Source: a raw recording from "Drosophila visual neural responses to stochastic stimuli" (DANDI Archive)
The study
The authors image neurons of the motion-detection circuit in the optic lobe of living fruit flies during visual stimulation. They alter ion channel expression in single cell types to ask how the timing of excitatory and inhibitory inputs sets the speed tuning of motion detection. Mi1 is an excitatory medulla input to the direction-selective T4 cells.

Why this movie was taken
It is a control (Mi1_ArcLD, female, no manipulation listed); the collection also has flies with the sodium channel NaChBac in Mi1. Mi1 neurons carry the voltage indicator ArcLight, which dims slightly on depolarisation. One two-photon fluorescence panel (930 nm excitation), grey scale, fixed contrast, gamma 0.8, 1 px smoothing, enlarged 2x. Scale and orientation are not recorded. The 195 frames each average 4 raw frames (1065-1844 of 8497), about 0.31 s apart at the stated 13 Hz, 0 to 59.69 s from the clip's start; a series header says 3 Hz, taken to be an error. Which stimulus was shown, and when, is not stored. Averaging may hide fast signals, and voltage signals may be too small to see. Frames appear already motion-corrected, which can leave black margins and jumps; bleaching is uncorrected. Horizontal stripes or uniform flicker are probably stray stimulus light.

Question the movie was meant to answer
Does ArcLight fluorescence in control Mi1 neurons change over time during the visual-stimulus session, and if so, where and how?

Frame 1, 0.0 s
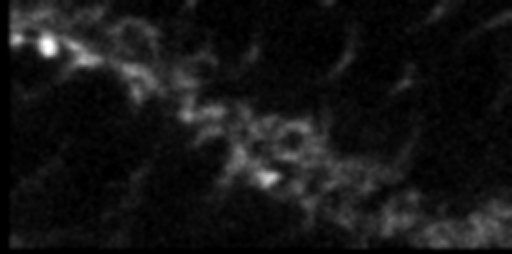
Mi1 neurons repeat once per visual column and carry brightness-increase signals through the fly's medulla. From other work, L1 releases glutamate that inhibits Mi1. Light hyperpolarises L1, lifting that inhibition, so Mi1 depolarises and its cholinergic terminals in the deep medulla excite T4 dendrites. T4 compares this excitation with inputs of different timing and position, so Mi1's response kinetics help set which motion speeds T4 prefers. This control fly lacks NaChBac, so its Mi1 cells should show their native membrane kinetics.

ArcLight sits in the membrane, and here it traces a continuous band of tangled Mi1 processes, probably one medulla layer where arbors of neighbouring columns meet. Thin, faint strands beside the band are probably Mi1 neurites running between layers. The dark-centred rings may be processes wrapping unlabelled partners, or membrane-outlined cell bodies; one plane cannot decide. The few brightest spots probably reflect dense membrane or high expression, not a particular voltage, because ArcLight's resting brightness varies with the amount of protein.

This frame is therefore a baseline of anatomy. A depolarised Mi1 arbor should dim slightly against its own earlier level, and repolarisation should restore it, whereas bleaching would lower all arbors slowly and without recovery.

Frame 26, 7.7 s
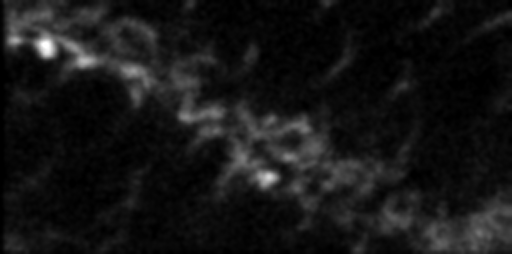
Mi1 neurons show no lasting or column-specific voltage change in these 7.7 s: the band keeps its pattern of bright and dim arbors. ArcLight does flicker, by about 3% (standard deviation), but the whole field flickers together and the dim tissue between arbors changes by a similar fraction. Laser power, detection or light loss in moving tissue would explain this most simply. A response shared by all columns is not excluded, because the dim signal may include out-of-focus Mi1 membrane.

The cells need not be silent. In other work, Mi1 depolarises when light increases and hyperpolarises when it decreases (PMC6079023). ArcLight signals are small, about 1% for a single sniff in mouse olfactory bulb (PMC4429559), and averaging over 0.31 s would blunt brief ones further. Columns viewing different parts of a stimulus need not respond together.

The thin neurites and ring-like profiles soften and sharpen slightly. Depolarisation should dim a process without redrawing its outline, so small movements through the focal plane probably explain this better. The brightest spots stay bright, which supports reading them as ArcLight-rich membrane, and bleaching is not obvious.

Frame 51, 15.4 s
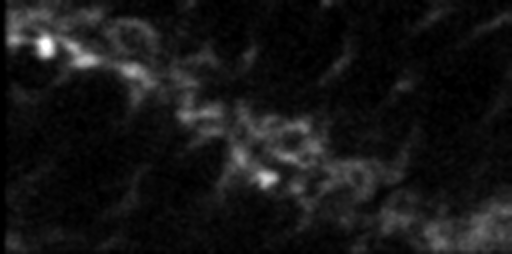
The Mi1 arbors show no column-specific voltage response, and most of their visible dimming belongs to the field-wide flicker. The middle of the band is fainter at 10.2 s, brighter at 12.9 s and fainter again at 15.4 s, but the whole field moves by similar amounts, about 5-7% to either side of its average. The branched arbors keep nearly the same level relative to the rest, so neither a local depolarisation nor a focus change is needed to explain them.

Underneath the flicker, the tissue shifts slightly, mainly before about 11 s. Relative to the whole field, the two processes beside the brightest spot end about a tenth brighter, while the arbors around a small ring-like profile farther along the band end about a tenth dimmer. Opposite swings of Mi1 potential in different columns could do this, but a slow change in the plane of section is likelier.

Steady average brightness over 15 s argues against a large, sustained shift in Mi1 potential. If the stimulus varies rapidly, as the study's title suggests, Mi1 would probably swing both ways around rest and largely cancel within each averaged frame. Bleaching is not obvious.

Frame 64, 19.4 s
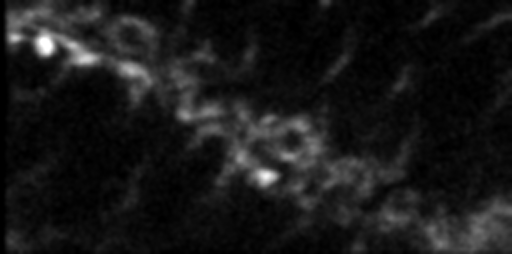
The Mi1 arbors again show no separable voltage change; the clearest event is a dimming and recovery of the whole field. Between 16.6 and 17.5 s everything loses about 14% of its brightness, and by 19.4 s it has all returned. The mid-band arbors fall and rise with it and stay within a few percent of the field average. A depolarisation shared by every column has the right sign. The dim tissue between arbors takes part too, so a change in illumination, detection or light loss in the tissue is the simpler explanation, though the two cannot be told apart here.

One neurite beside the band changes in form rather than only in brightness: it is a short blob at 15.4 s but an oblique strand from 16.6 s onward, probably because more of its length lies in the plane. The larger pattern of bright and dim arbors barely shifts in these 4 s, so movement is small.

The ArcLight-rich spots are as bright at 19.4 s as at any earlier time, so bleaching is still not evident. Graded responses in single columns would have to be smaller or faster than the flicker.

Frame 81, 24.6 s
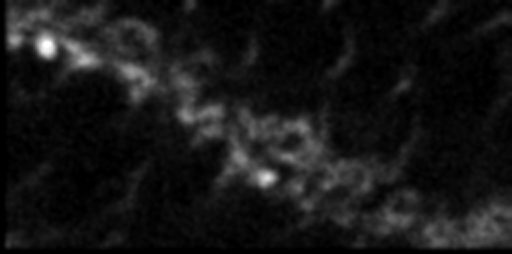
Mi1 membrane shows no voltage change that can be separated from tissue movement, and around 24 s the tissue itself moves. Until 22.8 s the ArcLight-rich mid-band spot dims and brightens with the whole field and holds its level relative to it. By 24.6 s it is nearly a tenth dimmer relative to the field, and the two processes beside the brightest spot have faded by a smaller amount.

Other membranes change in the opposite direction. The thin process hanging from the band near the brightest spot and the arbors farther along the band gain more than a tenth over the same few seconds, and one neurite beside the band shows a longer, curved course. The arrangement shifts between about 23.7 and 24.6 s and comes back close to that of the opening seconds. Depolarisation would dim each process in place, and even opposing responses would not recreate an earlier pattern so closely. The wider black margin from about 24.3 s fits a displacement.

The spot's late dimming therefore cannot be assigned to voltage, and a return to an earlier arrangement does not suit bleaching.

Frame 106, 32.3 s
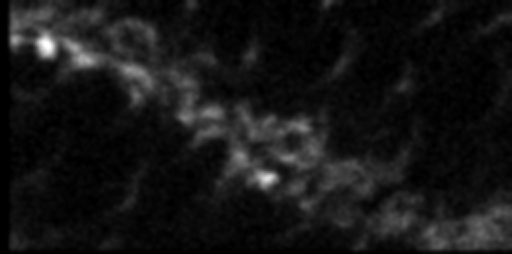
Mi1 neurons still show no voltage change that stands apart from tissue movement, now over about half the clip. The clearest step comes near 26 s, when the tissue is displaced again over about 0.6 s and the black margins widen. The arbors then stay close to their arrangement of the opening seconds.

The ArcLight-rich mid-band spot is dimmer around 27.1-28.3 s, by up to about a tenth relative to the whole field, and has recovered by 32.3 s. This dimming is local, so flicker does not explain it. A depolarisation has the right sign but would have to last over a second and be large for ArcLight. Because it follows the displacement, a slightly different section through the spot is likelier. Bleached ArcLight would not recover in place. The brightest spot, at the far end of the band, stays bright, but its centre is saturated on this display and could hide small changes.

The neurites on one side of the band are a little fainter at 32.3 s, partly because the whole field is dimmer than at 24.6 s. Any graded responses in single columns remain unresolved.

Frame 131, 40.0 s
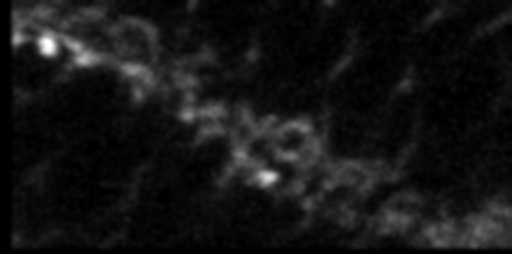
Mi1 neurons again show no separable voltage change, and most of the dimming in this interval is shared by the whole field. At 36.3 s the field is about 9% below its average and by 37.5 s it has recovered; the ArcLight-rich mid-band spot follows it closely. At 40.0 s the field is low again, which largely explains why the ring near the brightest spot looks fainter than at 32.3 s. This is neither bleaching nor a response confined to certain columns, but a brief voltage swing shared by all of them could hide within it.

A neurite beside the band shrinks to a short segment at 36.3 s and reappears as a longer strand by 40.0 s, and the mid-band ring becomes a cleaner outline. Voltage could dim or brighten these membranes, but it would not change how much of a neurite is visible, so slight shifts of the section probably continue.

The arrangement of bright and dim arbors is otherwise stable, which suggests that the tissue wavers around one position here rather than drifting. Native Mi1 responses, expected to be brief and small, would probably need averaging over repeated stimuli to emerge.

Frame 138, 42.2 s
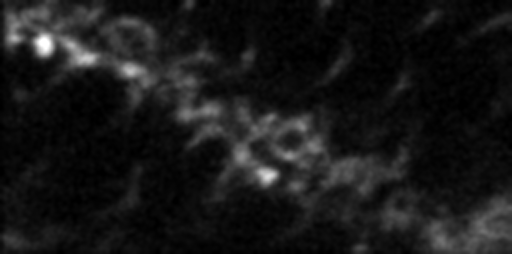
Mi1 neurons show no separable voltage change over these 2.2 s, but the tissue makes a clear move at the end. From 40.3 to 42.2 s the whole field brightens by about 15%, dim tissue included, so this rise alone does not single out Mi1 membrane. Between 41.8 and 42.2 s the arrangement also changes abruptly, in one of the larger frame-to-frame steps so far.

Relative to the field, the processes beside the brightest spot gain roughly 6-12% in that step, while the arbors around the small ring-like profile farther along the band lose about as much. Tangled membrane along that same edge of the band, just past the mid-band spot, fades, and the mid-band ring becomes a crisp, nearly closed outline. Depolarisation in some columns and hyperpolarisation in others could produce both signs, but would not sharpen a ring, and the black margins disappear at the same moment. A displacement of the tissue is therefore the likely cause.

The ArcLight-rich spots stay bright, so there is no sign of bleaching. Small responses confined to single columns remain possible.

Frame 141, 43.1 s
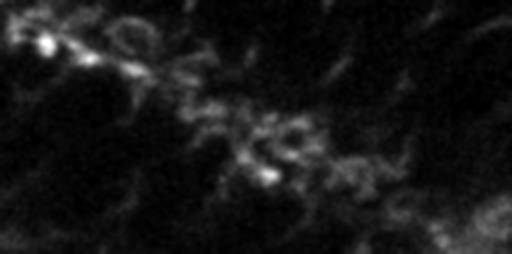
Mi1 neurons show no voltage change here that can be separated from movement; over 0.9 s the tissue keeps moving in the direction of the last step. The processes beside the brightest spot brighten by up to another tenth relative to the field, and the patch of arbors beyond the mid-band spot also gains and regains branched texture. The arbors around the small ring-like profile farther along the band dim by a further tenth. Steady, opposite changes on the two edges of the band suit a moving section better than a common Mi1 response.

Membrane outlines change as well. The mid-band ring, nearly closed at 42.2 s, blurs at 42.5 s and then reads as a broken outline. The ring near the brightest spot gains a crisper rim, and a thin process hanging from the band close to it reads as a curved tail by 43.1 s.

Mi1 processes cannot plausibly grow and retract this fast, and a voltage swing would change their brightness rather than their course. The ArcLight-rich spots show no loss that would suggest bleaching.

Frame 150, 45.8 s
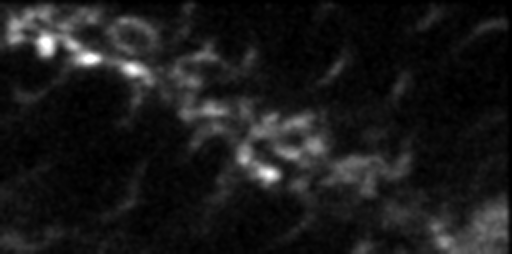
Mi1 neurons still give no voltage signal that stands apart from movement. The two ArcLight-rich processes beside the brightest spot vary little until 45.5 s, then look brighter and more compact at 45.8 s. Nearly half of that rise is shared: the whole field brightens by about 9% in the same frame and reaches its highest level of the clip so far. The remaining gain, roughly a tenth, is local to these processes. ArcLight brightens on hyperpolarisation, so a negative swing is possible. However, the arbors farther along the band dim relative to the field by a similar amount, and a black margin appears, so a further displacement is the likelier cause.

The neurites nearby support this. A faint process beneath the brightest spot becomes traceable as a continuous arc by 44.9 s, while the curved tail that had appeared by 43.1 s fades again. On the other side of the band, one neurite gains a clearer strand. Neither polarity of voltage change would alter these courses. The undiminished bright spots again argue against obvious bleaching.

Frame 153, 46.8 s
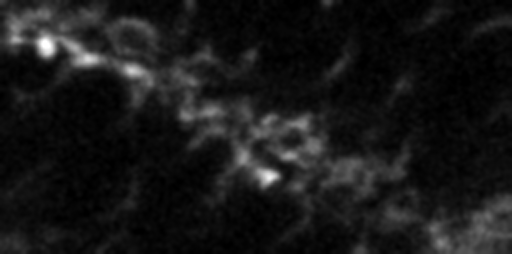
The two ArcLight-rich processes beside the brightest spot dim through the whole of this second, losing about a fifth to a quarter of their brightness. About half of the loss belongs to the field, which falls by 10%; the rest is local. Depolarisation has the right sign, but the local loss is larger than the few percent expected of Mi1 responses in ArcLight. The nearer process also loses its compact core and merges with the strand leading to it, so dense membrane is probably leaving the focal plane. This reverses the brightening at 45.8 s.

Other Mi1 membranes change in the opposite direction. The small ring-like profile farther along the band emerges as a faint loop and gains about a quarter relative to the field. The arc beneath the brightest spot breaks up and fades, while the mid-band ring opens around a darker centre. A voltage change shared by all columns would not produce this mixture. The brightest spot shows no obvious loss, although saturation could hide a small one, and such local dimming does not resemble bleaching.

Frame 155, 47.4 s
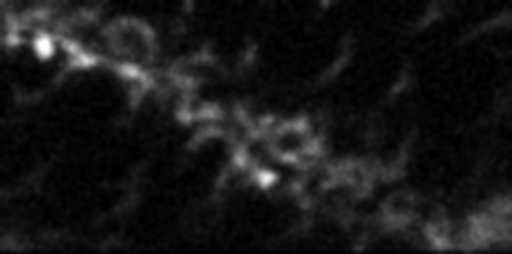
Mi1 neurons show no voltage change that stands apart from movement over these 0.6 s; the tissue continues back toward its earlier position. By 47.4 s the arrangement of bright and dim arbors is closer to that of the first 40 s than at any time since about 43 s. The ArcLight-rich mid-band spot looks rounder but keeps its brightness. The arbors beyond it fade by about 6% relative to the field and lose some branching, whereas those around the small ring-like profile farther along the band gain.

Depolarisation could account for the fading but not for the changes of form. A thin neurite hanging from the band beyond the mid-band spot reads as a curved tail at 47.1 s and has nearly gone by 47.4 s. An oblique process within the band becomes traceable near the mid-band ring. Opposite voltage swings in different columns could not redraw these courses, and the new black margin fits displacement. The ring keeps its dark centre, and the brightest spot shows no visible loss, so a shared Mi1 response or bleaching remains unsupported.

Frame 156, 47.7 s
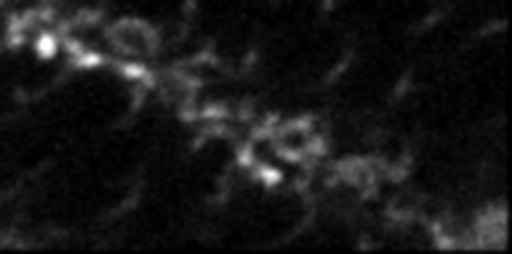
The tissue jumps in this single 0.3 s step, the largest frame-to-frame change so far, and no Mi1 voltage change can be separated from it. The arrangement returns most of the way to that of 45.8 s. The two ArcLight-rich processes beside the brightest spot gain about 12% relative to the field and look more compact, while the arbors around the small ring-like profile farther along the band lose nearly a fifth. Repolarisation would brighten membrane, but it would not reshape it or dim other columns at once.

The mid-band spot stretches toward the process beside it and keeps its level relative to the field, which itself brightens by about 5%. The ring's dark centre narrows, while the gap next to it gains a more complete border. Below the band, the thin neurite that had nearly gone by 47.4 s is again traceable as a faint curved tail. It probably left and re-entered the focal plane rather than retracting and regrowing within 0.6 s. The wider black margins fit such a displacement, and small responses in single columns remain hidden beneath it.

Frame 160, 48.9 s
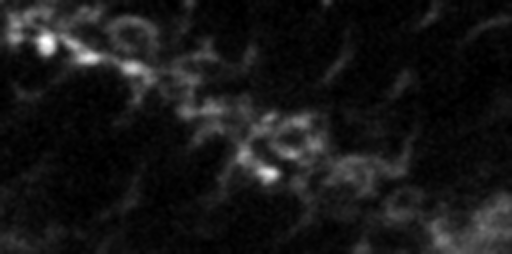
Mi1 neurons give no separable voltage signal over these 1.2 s; two different changes overlap. First, by 48.0 s the tissue moves partly back. The two ArcLight-rich processes beside the brightest spot lose their intense cores and about a tenth of their brightness, while the small-ring arbors farther along the band gain. Then the whole field dims by about 9% between 48.3 and 48.9 s. Relative to the field, the two processes recover most of their level by 48.9 s, so their continued dimness is mainly this shared fall. The brightest spot falls by more than the field does.

A depolarisation shared by all columns has the right sign for the second change. However, the fading is strong for ArcLight, and its resemblance to earlier field-wide flicker suggests illumination or light loss in the tissue.

Thin membranes meanwhile become clearer. By 48.9 s one neurite beside the band reads as a long arc, and a small ring-like profile emerges farther along. Voltage would not draw these outlines, so a slightly different section probably explains them. The abrupt first step does not resemble bleaching.

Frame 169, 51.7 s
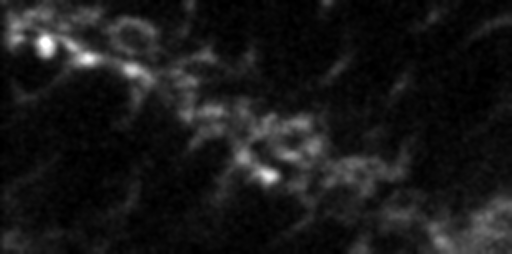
Mi1 neurons show no separable voltage change over these 2.8 s, and the larger arrangement of the tissue is steady. Brightness rises and falls by several percent across the whole field, lowest near 50.5 s. The two ArcLight-rich processes beside the brightest spot follow that flicker and hold nearly constant relative to it, above their level in the opening seconds. Mi1's normally brief responses would not be expected to hold one group of processes at a new level for so long, and progressive bleaching would lower it. A displacement that has largely persisted remains the likelier cause.

Finer membranes still come and go. The small ring-like profile farther along the band blurs at 49.2 s, returns at 49.8 s and is only a flattened smear by 51.7 s, while the arc beneath the brightest spot becomes traceable at 50.8 s and again at 51.7 s. The ring near that spot ends with a more complete rim, as the mid-band ring's border becomes patchier. Voltage could not redraw these outlines in opposite ways, so small shifts probably continue, with any single-column responses hidden beneath them.

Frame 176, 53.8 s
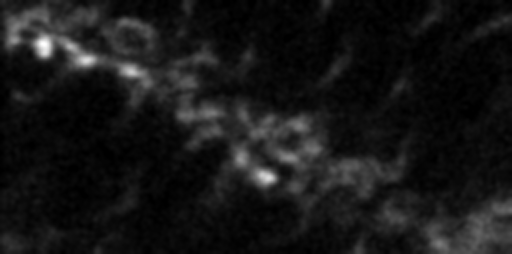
Mi1 neurons show no voltage change separable from movement and flicker over these 2.1 s. The arbors and the three ArcLight-rich processes at the far end of the band end dimmer, mostly because the whole field falls by about 12% between 52.9 and 53.8 s. A shared depolarisation has the right sign. The size of the fall and its resemblance to earlier field-wide dips make illumination or light loss in the tissue likelier, though a weak voltage component cannot be excluded. A fall this quick does not suit bleaching. Relative to the field, the two processes beside the brightest spot lose less than a tenth, as the tissue moves slightly back toward its earlier position.

Thin membranes again change in form. The arc beneath the brightest spot is traceable at 52.3-52.9 s, but by 53.8 s its middle has faded and mainly its two ends remain. The mid-band ring, clear around 53.2-53.5 s, becomes patchier. Small shifts of the section probably explain these changes.

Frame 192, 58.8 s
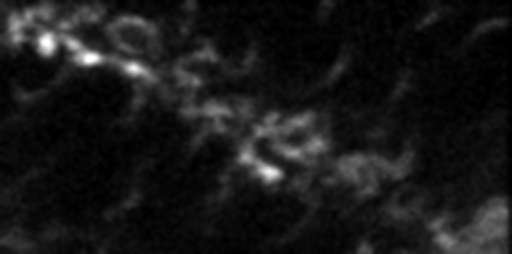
Mi1 neurons end this nearly complete minute without a voltage change that stands apart from movement. The two ArcLight-rich processes beside the brightest spot recover by 55.1 s, so bleaching does not explain their dimness at 53.8 s. They dip again at 57.8 s, just after the whole field falls to about 7% below average at 57.5 s.

The main event is an abrupt displacement between 58.5 and 58.8 s, second in size only to that at 47.7 s. The two processes gain up to about a tenth relative to the field and become compact, while the arbors around the small ring-like profile farther along the band, visible through 57.2 s, fade. The mid-band spot stretches into a continuous strand with the process beside it, and the adjoining gap gains a clear curved border. A shared repolarisation could brighten the processes but would not dim other arbors or redraw outlines, and a new black margin appears at 58.8 s.

The arbors' persistence argues against a large, sustained Mi1 response, but leaves brief responses of a few percent untested.

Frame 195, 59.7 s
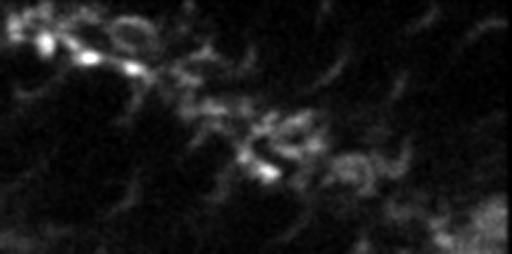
Mi1 neurons finish the clip without a voltage change that stands apart from movement. The tissue stays in the position reached at 58.8 s: the ArcLight-rich spots hold their brightness or, in the process farther from the brightest spot, gain a little, and the mid-band spot stays joined to the process beside it. The arbors just beyond it alternate between a diffuse patch and a curved loop. Membrane potential could not redraw these processes, so small shifts probably continue to the end.

Across the minute, ArcLight fluorescence in these control neurons changes in two ways. The whole field flickers by a few percent, and particular arbors brighten or dim together with altered outlines. The processes beside the brightest spot end about half as bright again as at the start, while arbors farther along the band end about a third dimmer, so these changes have not fully reversed. Their opposite signs fit displacement better than bleaching or a shared shift in Mi1 potential. Brief native responses of a few percent remain possible; finding them would require averaging single columns, at the raw frame rate, over known stimulus times.

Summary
Mi1 neurons carry brightness-increase signals through each visual column. From other work, light relieves L1's inhibition, Mi1 depolarises (PMC6079023), and its probably cholinergic terminals contact T4 dendrites (PMC5435463). Mi1's membrane kinetics therefore help set T4's speed tuning. ArcLight, which dims on depolarisation, outlines a band of Mi1 arbors and thin neurites beside it.

Two changes run through the minute. The whole field flickers by about 4% (standard deviation), arbors and dim tissue alike. Separately, the tissue is displaced. It shifts slightly over the first 11 s, moves back near its opening arrangement at 24-26 s and stays there to about 40 s. At 42-46 s it moves much farther, returns partway by 47.4 s, jumps out again at 47.7 s, and makes a last jump at 58.8 s. Each move brightens and dims nearly the same arbors, as if the tissue travelled along one path. Neurites cannot plausibly remodel this quickly, so movement through the focal plane, probably with some in-plane shift, is the likely cause.

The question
The movie answers this partly. ArcLight fluorescence does change. By the last second the processes beside the brightest spot are about 57% brighter than at the start, and the mid-band ring about a quarter brighter, while arbors around a small ring farther along the band are about 35% dimmer. The opposite signs, altered outlines and repeated pattern favour displacement over bleaching or a shared voltage shift. The field-wide flicker appears in two other control recordings at similar size, and dim tissue shares it, so illumination, detection or light loss is the simplest reading; a response common to all columns could be hidden in it. Whether Mi1 responded to the stimulus is not answered. In the quietest stretches, single arbors still vary by 2-5% after the shared flicker is removed, so responses of a few percent would be missed, and stimulus times are missing.

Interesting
1. The tissue moves back and forth along one path, slightly before 40 s and strongly after 42 s. Muscle contraction, gut movement or a change in the fly's behaviour could push the brain. I am fairly sure of the displacement but not its source. Filming the fly while imaging a second, voltage-insensitive membrane marker would test this.

2. The field-wide flicker could be laser or detection noise, light loss as the tissue moves, or partly a shared Mi1 response. I favour the first two, with moderate confidence. Repeating the recording in darkness, or with a voltage-insensitive marker in Mi1, would separate them.

3. Ring-like profiles with dark centres recur within the band, most clearly near the brightest spot and in mid-band. They might be Mi1 arbors surrounding unlabelled partners in a column, or outlined cell bodies. My confidence is low from one plane. A z-stack with nuclear and column markers, compared with connectome reconstructions, would decide.

